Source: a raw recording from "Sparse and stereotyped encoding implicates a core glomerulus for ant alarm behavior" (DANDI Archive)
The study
The authors image odour-evoked calcium responses in the antennal lobe, the brain's first smell centre, of living clonal raider ants (Ooceraea biroi). They ask how alarm pheromones are represented across glomeruli and how alike this is between individuals.

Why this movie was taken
It is one of many recordings in which an ant receives an alarm pheromone, a general odorant or paraffin oil (negative control). It belongs to the unilateral alarm pheromone set and was not chosen for what it shows. Here a worker (97-104 days adult) gets 48% 4-methyl-3-heptanol, an alarm pheromone, from 2.3 to 7.3 s (file metadata say triggered at 3 s). Olfactory sensory neurons express GCaMP6s (ObirOrco-QF2, 15xQUAS-GCaMP6s), brighter when calcium rises. Right antennal lobe; up is lateral, right is anterior, though the picture may be rotated or mirrored. Two-photon maximum projection of 8 planes, 15 µm apart, 35-140 µm deep, so depth is lost. Left: fluorescence, dim planes brightened. Right: largest dF/F among planes against the first two volumes, black 0% or less to white +194%; falls are not shown, and movement or depth drift can cause speckle, patches or bright edges. Sideways shifts corrected; bleaching not. 40 volumes, about 1.2 s apart, 0-47.18 s; 0.385 µm per pixel.

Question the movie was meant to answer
Does fluorescence in the antennal lobe change around the odour, and if so where, when and for how long?

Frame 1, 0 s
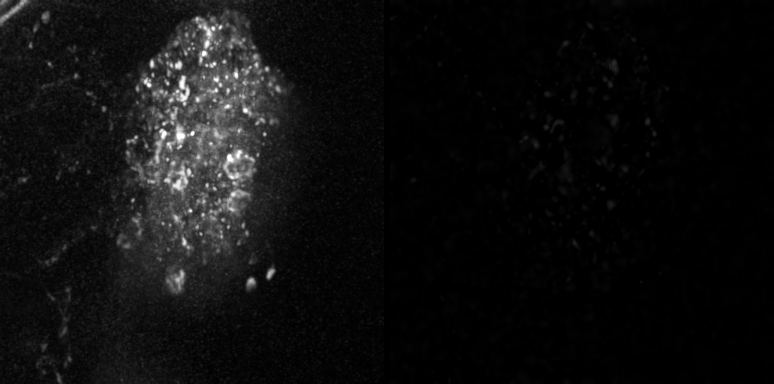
The antennal lobe is at rest, holding only the baseline calcium of its sensory axons before any pheromone arrives. Olfactory sensory neurons, whose cell bodies sit in the antenna, send axons here that end in glomeruli, each generally collecting axons from neurons that share one odorant receptor. Ants have unusually many, about 500 in this species. When odour opens the receptor-Orco channels, spikes travel to the terminals, calcium enters and transmitter is released onto projection neurons and local interneurons. GCaMP6s is driven by Orco regulatory sequence, so it should report this sensory input rather than the lobe's output, and Orco-negative glomeruli should stay largely dark.

Resting fluorescence fills an elongated neuropil packed with bright puncta, probably axonal swellings and terminals, and a few ring-like profiles, perhaps glomeruli with labelled axons around their rims. The sparse fibres beside the lobe are of uncertain identity. The change map is almost empty, with faint scattered specks and no glomerulus-sized patch; since this volume is part of its own baseline, that is expected and does not prove silence.

The coming 4-methyl-3-heptanol pulse asks which glomeruli receive alarm input, whether few or many, and how long their terminals stay active.

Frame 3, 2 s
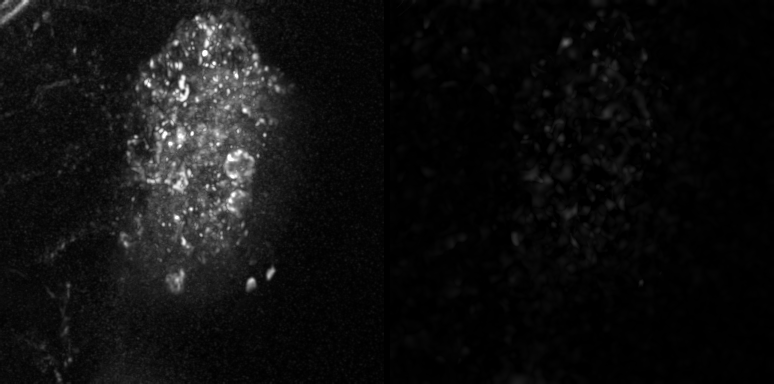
The sensory terminals still show no recognisable pheromone response, although the odour window is just opening. The change map gains a faint speckle scattered through the whole neuropil, but no glomerulus-sized patch stands out, and the ring-like profiles keep roughly their resting brightness. This is the first volume outside the baseline, so some rise in speckle is expected from noise alone. Several puncta also change shape or relative brightness from volume to volume, as they would if the living brain moved slightly in depth, which probably accounts for much of the rest.

A short lag would be unsurprising: vapour must reach the antenna, enter the sensilla and open receptor-Orco channels before spikes load the terminals with calcium, and GCaMP6s itself rises over a few hundred milliseconds. With volumes 1.2 s apart and the trigger time uncertain (2.3 or 3 s), this volume cannot separate late odour arrival from a response still too small to see.

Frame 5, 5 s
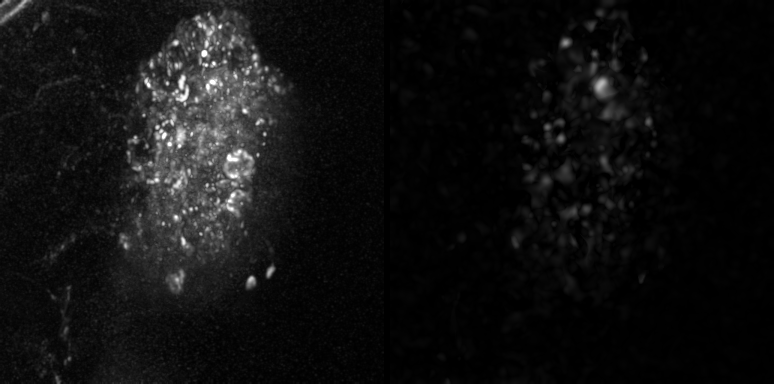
Sensory axons in one small spot toward the tapered, probably lateral, end of the lobe brighten, but so early that the pheromone cannot yet be named as the cause. A rounded patch about 6 µm across emerges in the change map by 4 s and nearly doubles by 5 s, with a dimmer neighbour beside it. A local rise over two volumes would fit axons of one receptor type firing together, whether driven by odour or spontaneously. However, in another recording of this ant with the same odour and timing, nothing comparable rises at this place, and a related study of the same ant line used its first five volumes as baseline because responses were not typically seen before then (PMC11265976). A response peculiar to this trial remains possible.

Most of the lobe has not joined in: the large ring-like profiles keep about their resting brightness. Smaller specks strengthen across the neuropil in the same volumes, while puncta in the fluorescence change shape, so the tissue is probably moving in depth. That movement could also bring bright terminals into view at the spot.

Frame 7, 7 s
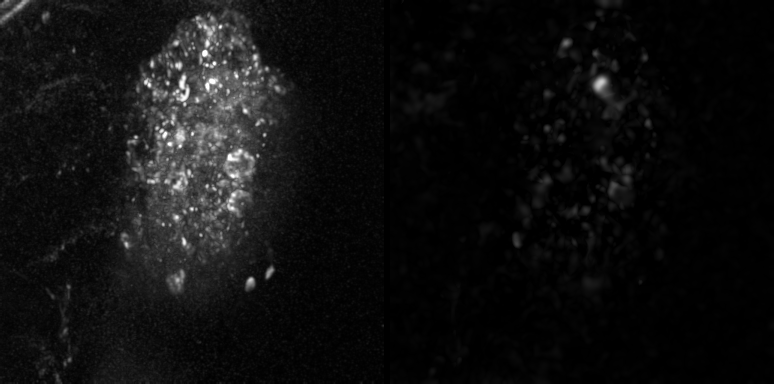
Sensory terminals at two new places begin to load with calcium at 7 s, and these are probably the first input driven by the pheromone. A faint patch appears beside the ring-like profiles and a fainter, blurrier one near the opposite, probably medial, end. They lie almost 40 µm apart yet start in the same volume, while specks across the lobe fade, so a shared signal from the antenna explains them better than tissue movement. In another recording of this ant with the same odour, the same two places start at the same time, which suggests that vapour reaches the antenna only about now, several seconds after the nominal start. A haze over the fibres outside the lobe does brighten slightly, so some movement continues.

The earlier spot near the tapered end stays as bright at 6 and 7 s as at 5 s, while its dimmer neighbour and many specks weaken. Drift shared by the whole lobe therefore does not fully explain it, but spontaneous firing or a local change in depth could. It began before the other two and is not seen in the second recording, so its link to the odour is doubtful.

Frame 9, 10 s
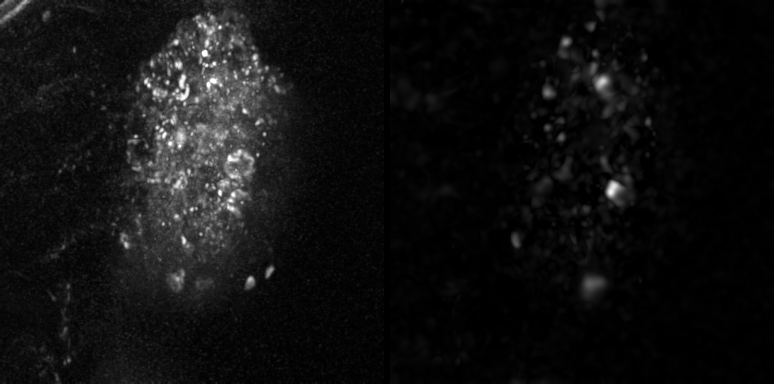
Sensory terminals in two places are now loading with calcium together, as expected if one odour pulse has reached the antenna and drives at least two receptor types. The patch beside the ring-like profiles and the blurrier one near the probably medial end both climb steeply at 8 s and again by 10 s, and new bright structure also appears in the fluorescence at both. Their rises match volume for volume, and the haze over the outside fibres fades meanwhile, so calcium entry is far more likely than drift. The same pair rises with the same timing in another recording of this ant, and a similar pair in two other ants given this odour.

The rise comes around the nominal end of the odour. Since it is so repeatable, delayed delivery is the simplest explanation: a related study describes a 3 s delay before stimulus air was redirected through the odour vial (PMC11265976), and air must still travel to the ant. An odour-offset response cannot be excluded.

The early spot near the tapered end holds its brightness without rising further, so it does not follow the new input. A small spot at the lobe's margin and various specks also strengthen at 10 s; weak responses and movement cannot be separated there.

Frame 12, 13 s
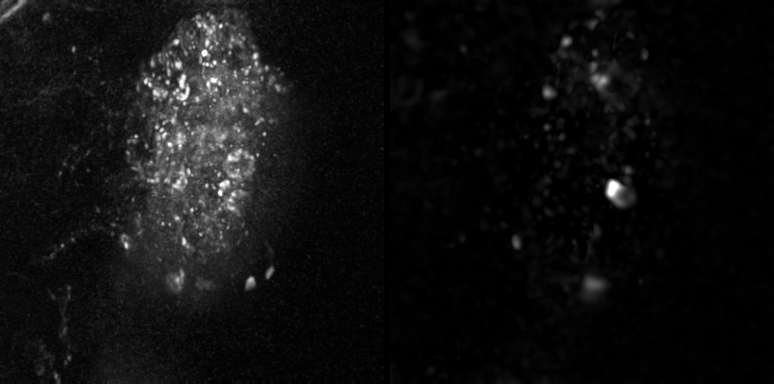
The terminals beside the ring-like profiles are approaching full calcium load, while those near the probably medial end have already levelled off. The first patch strengthens and widens to 12 s, to about 6 µm across at its bright edge, then almost stops rising by 13 s. Its brightest part reaches the top of the display scale, so any further rise there would be hidden. A dimmer flank may be a second glomerulus or unevenly innervated tissue. The medial patch stays level from 10 to 13 s. Specks elsewhere fade at 13 s without dimming either patch, which argues against movement of the whole lobe as their source. A plateau would arise if continued axon firing balances calcium removal.

The early spot near the tapered end dims and breaks into fragments by 13 s, just as the other two are near their highest. Its axons may be falling silent as calcium is removed, or tissue may be shifting in depth. Running out of step with the two sites that repeat between recordings, it looks still less like a direct response to the pheromone.

Activity remains restricted to a few places.

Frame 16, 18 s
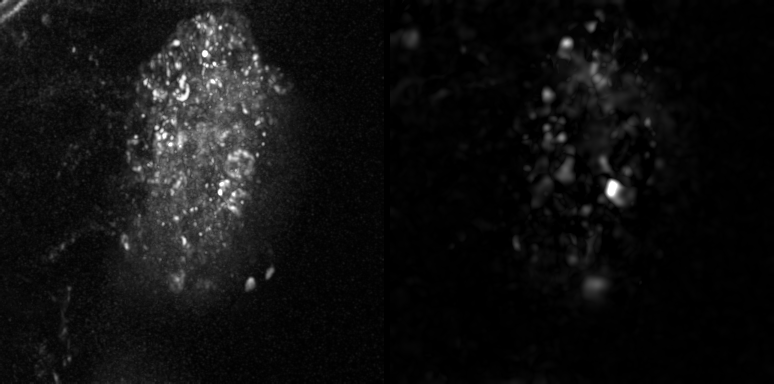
Calcium in the terminals beside the ring-like profiles reaches its peak at about 17 s and barely falls by 18 s, well after the nominal end of the pulse. The fluorescence there is nearly double its resting level at the peak. GCaMP6s alone should not hold it this high for so long, so the axons probably keep firing, kept active by lingering pheromone or slow receptor deactivation. The same slow plateau appears in another recording of this ant, so lasting calcium is a better reading than a chance shift of tissue. The dimmer flank fades by 17-18 s, as if a second input were already ending, although movement could also change it.

The probably medial patch peaks a little earlier and has just begun to decline by 18 s.

The early spot remains as weak fragments in a growing haze. Across the middle of the lobe, many specks and an irregular wedge strengthen gradually. A rounded profile far outside the lobe and some outside fibres brighten over the same interval, which favours slow movement in depth over recruitment of new glomeruli.

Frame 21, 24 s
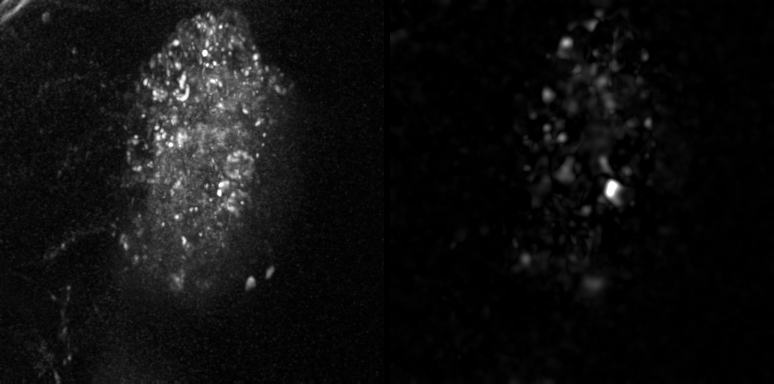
The two pheromone-responding groups of terminals now part ways: those near the probably medial end are clearing calcium, while those beside the ring-like profiles still hold most of theirs. The medial patch falls smoothly and by 24 s has lost about half of its rise. The core beside the rings loses only about a tenth, much of that hidden in the change map because the patch sits at the top of its scale. Both groups meet the same vapour, so the difference probably lies in their receptors or axons: a more sensitive receptor would keep responding to traces of pheromone, and a receptor that deactivates slowly would do the same. The core's flank goes on fading.

Around the early spot, haze and fragments dim modestly, apart from a small patch beside it that appears at 19 s and weakens by 24 s. The wedge and specks wax and wane only slightly, as expected of tissue resting at a displaced depth.

Another small patch appears abruptly at 22 s near the probably medial margin and stays lit through 24 s. So late and so sudden, it is more likely movement or spontaneous activity than delayed odour input.

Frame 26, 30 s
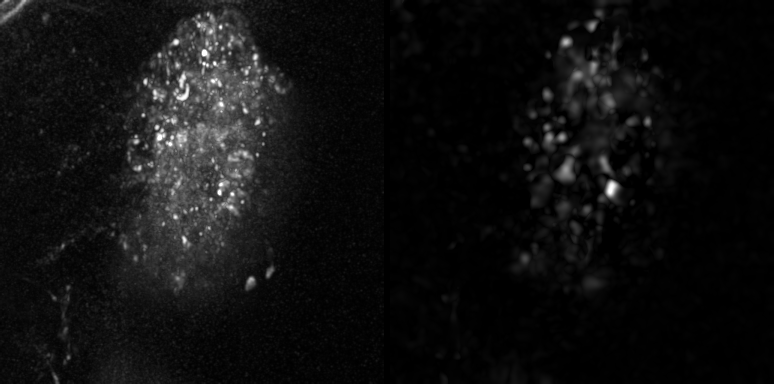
The terminals beside the ring-like profiles are now clearing calcium, slowly and steadily, more than 20 s after the nominal end of the pulse. Their fluorescence falls from volume to volume between 24 and 30 s and loses about a quarter of its peak rise. The change map hides the start of this decline because the brightest part stays at the top of the scale; the patch is visibly narrower and dimmer by 30 s. The probably medial patch also keeps falling, to under a third of its rise. Such gradual declines fit pheromone leaving the receptors, or receptors closing slowly, while pumps and exchangers remove calcium.

The rest of the lobe moves the other way. After a slight dip at 25 s, the wedge, many specks and the haze around the early spot brighten together from 28 to 30 s. With no new odour, so broad a rise is probably tissue shifting in depth rather than renewed receptor firing, although spontaneous activity is possible; the large ring also loses definition. Since both responding groups continue their own smooth course through this change, their decline is mostly calcium rather than position.

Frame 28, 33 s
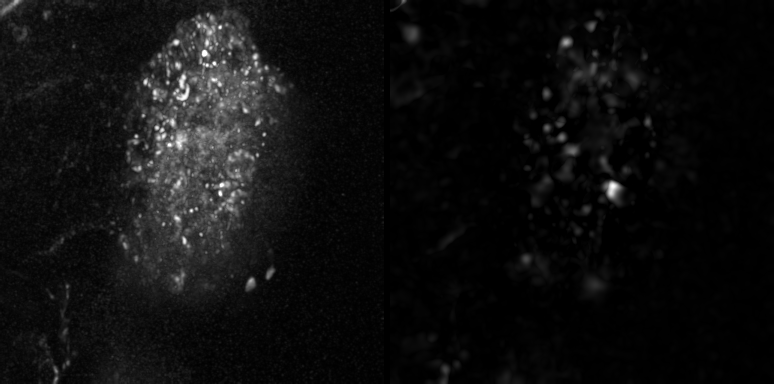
The lobe most likely moves abruptly in depth here, rather than many axons falling silent together. Little changes at 31 s, but by 33 s the wedge and many specks dim within one volume, just as fibres and a rounded profile well outside the lobe brighten. Calcium clearance could dim terminals, but it would not bring unrelated outside structures into view at the same moment. This supports reading the earlier broad rise as movement rather than late pheromone input.

The terminals beside the ring-like profiles behave differently: their core stays at about two-thirds of its peak rise and broadens slightly as its flank partly recovers, so the slow decline pauses. The probably medial patch also keeps its strength. Because both outlast a shift that removes most of the wedge, their signal is better explained by calcium that is still raised than by tissue position, although movement can alter the apparent strength by a little. There is no clear new response.

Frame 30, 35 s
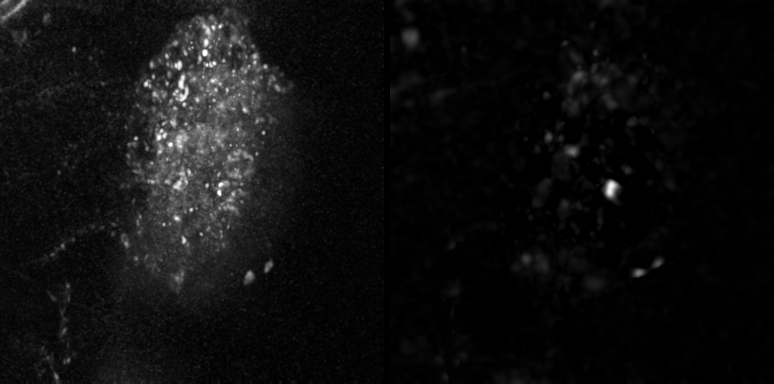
The terminals in the core beside the ring-like profiles are still loaded with calcium, almost 28 s after the nominal end of the pulse, though well below their peak. They keep roughly 60% of their peak rise through 35 s, with a bright edge and a shrunken flank, while the specks around them dim at 34 s and mostly stay low. Survival across differing tissue positions, and a similarly slow decline in another recording of this ant, point to a genuinely long calcium rise, probably sustained by lingering pheromone or slow receptor deactivation.

The tissue is still moving: two rounded bodies just outside the probably medial end, perhaps labelled cell bodies, jump about 3 µm toward the lobe at 35 s and light up in the change map as narrow edges. That is displacement, not firing. The probably medial patch, already in slow decline, drops sharply in that same volume, so part of this drop is probably positional. Diffuse haze near the early spot partly returns, without a compact patch that would suggest renewed input.

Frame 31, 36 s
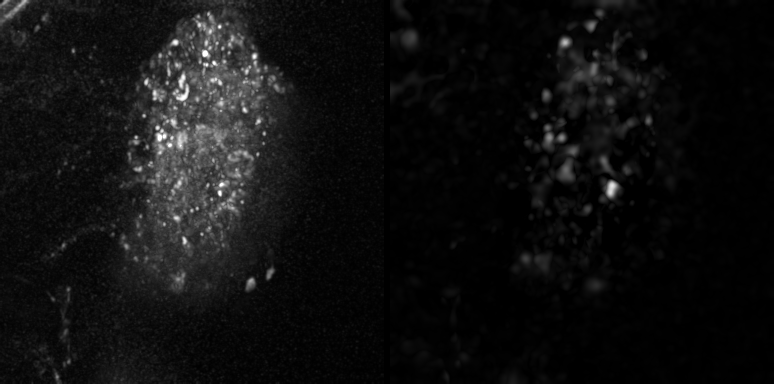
The lobe appears to spring back toward its earlier depth, rather than its axons firing again. Within one volume the wedge and many specks across the neuropil return. GCaMP6s could rise that fast, but in the same volume the two rounded bodies outside the probably medial end lose their bright edges, as if they had moved back, and a ring-like profile at the lobe's margin becomes clearer. Loss and return of the wedge alongside displaced outside structures make tissue position its likeliest cause, strengthening my 33 s reading; a burst of spontaneous input is less likely.

The terminals in the core beside the ring-like profiles stay close to their previous strength and outline through this reversal. They therefore still look loaded with calcium about 29 s after the pulse, although bright tissue displaced since the baseline could inflate the signal. The probably medial patch stays weak, and the haze near the first spot gains scattered specks but no compact patch that would suggest renewed pheromone input.

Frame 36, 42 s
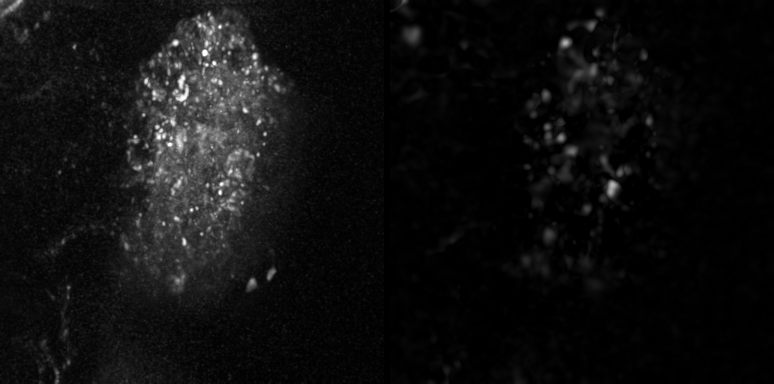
The terminals in the core beside the ring-like profiles go on clearing calcium slowly, and by 41-42 s have lost about half of their peak rise. The decline is gradual from 36 to 42 s rather than a sudden step, so it looks like input that wanes over tens of seconds instead of a response that switches off. Fluorescence across the lobe as a whole scarcely changes over this interval, so bleaching contributes little. Small specks beside the core strengthen from 39 s, with no odour to drive them, and more likely reflect shifting tissue than recruited terminals.

The probably medial patch is now close to its resting level, so its terminals have cleared calcium much sooner than the core.

Across the rest of the lobe, the haze near the early spot and the wedge peak around 38 s, then fade over several volumes, with the wedge changing outline. As this returning signal was probably positional, slow settling in depth explains its loss better than calcium clearance. A small separate patch appears near the medial end at 42 s, and a single volume cannot distinguish spontaneous input from movement.

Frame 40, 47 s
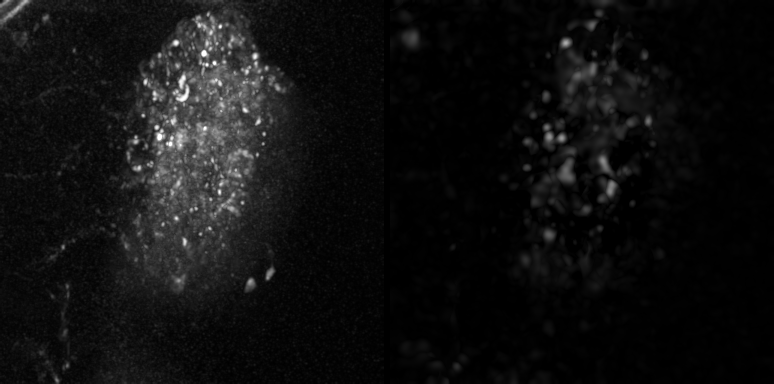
The terminals in the core beside the ring-like profiles are still clearing calcium as the recording ends, about 40 s after the nominal end of the pulse. By 46 s they keep about a third of their peak rise. Between 46 and 47 s the core narrows and dims further, but an elongated streak and a triangular patch nearby brighten and haze spreads toward the tapered end. The large ring blurs and structures outside the lobe change in the same volume, so another depth shift probably exaggerates this last drop. The small patch that appeared near the medial end at 42 s is still present and brighter at 47 s, without any odour to explain it.

The most convincing pheromone responses are the core and the probably medial patch: they start together at about 7 s, recur at the same places in a second recording of this ant, and decay smoothly while specks come and go around them. The medial terminals are back near rest, whereas the core has not quite returned. The early spot near the tapered end does not recur and is uncertain. Detected input is sparse, though this much movement could hide weaker glomeruli.

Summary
Olfactory sensory axons carry receptor-specific input from the antenna into antennal lobe glomeruli, where calcium entry triggers transmitter release; GCaMP6s reports that calcium in Orco-lineage axons. At about 7 s, axons at two sites almost 40 µm apart began to load with calcium together: a core beside the ring-like profiles and a blurrier patch near the probably medial end. Both climbed steeply by 10 s. The core peaked at about 17 s and declined slowly, still above rest at 47 s; the medial patch peaked slightly earlier, was halved by about 24 s and was near rest by 42 s. A compact spot near the tapered, probably lateral, end had brightened earlier, from 4 s, and broke up by 13 s; it is probably spontaneous activity or movement. The wedge and specks that waxed and waned are better explained by brain movement: at 33-36 s they vanished and returned as structures outside the lobe shifted.

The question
Yes, at a few places. The core beside the ring-like profiles and the medial patch start at about 7 s and reach half their peak at about 8-9 s, late in or just after the nominal odour window. The core falls to half at about 40 s, the medial patch at about 25 s. Both recur at the same places and times in a second recording of this ant with this odour, and similar pairs appear in two other ants, so delayed arrival of the vapour is more likely than an odour-offset response. With another alarm compound, 6-methyl-5-hepten-2-one, this ant shows neither, which argues for odour specificity. The early spot does not recur, so I would not count it. Most of the lobe shows no convincing odour-locked rise, in line with the sparse alarm responses reported for this species (PMC11265976). No paraffin oil recording was available, and movement could hide weak glomeruli.

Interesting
1. Two input sites start together but clear at different speeds, with falls to half about 15 s apart. Both meet the same vapour, so receptor sensitivity or deactivation, or presynaptic inhibition, may differ. I am confident of the difference, which recurs in the second recording, and unsure of the cause. Pulses at several concentrations, with measured vapour at the antenna, would test it.

2. The large ring-like profile is probably a glomerulus with sensory axons concentrated at its rim. It does not respond here, yet in the recording of this ant with 6-methyl-5-hepten-2-one the ring itself brightens from about 8 s, so the two alarm compounds seem to enter through different glomeruli. Synaptic and projection-neuron labelling would show the rim arrangement; repeated trials would confirm the tuning.

3. The spot near the tapered end brightens before the shared onset. With 6-methyl-5-hepten-2-one, a different spot about 10 µm away also rises early, from 2 s. Spontaneous activity in particular receptor types is possible, but so is movement in depth; my confidence is low. Long recordings without odour, with a calcium-insensitive reference fluorophore, would separate these.

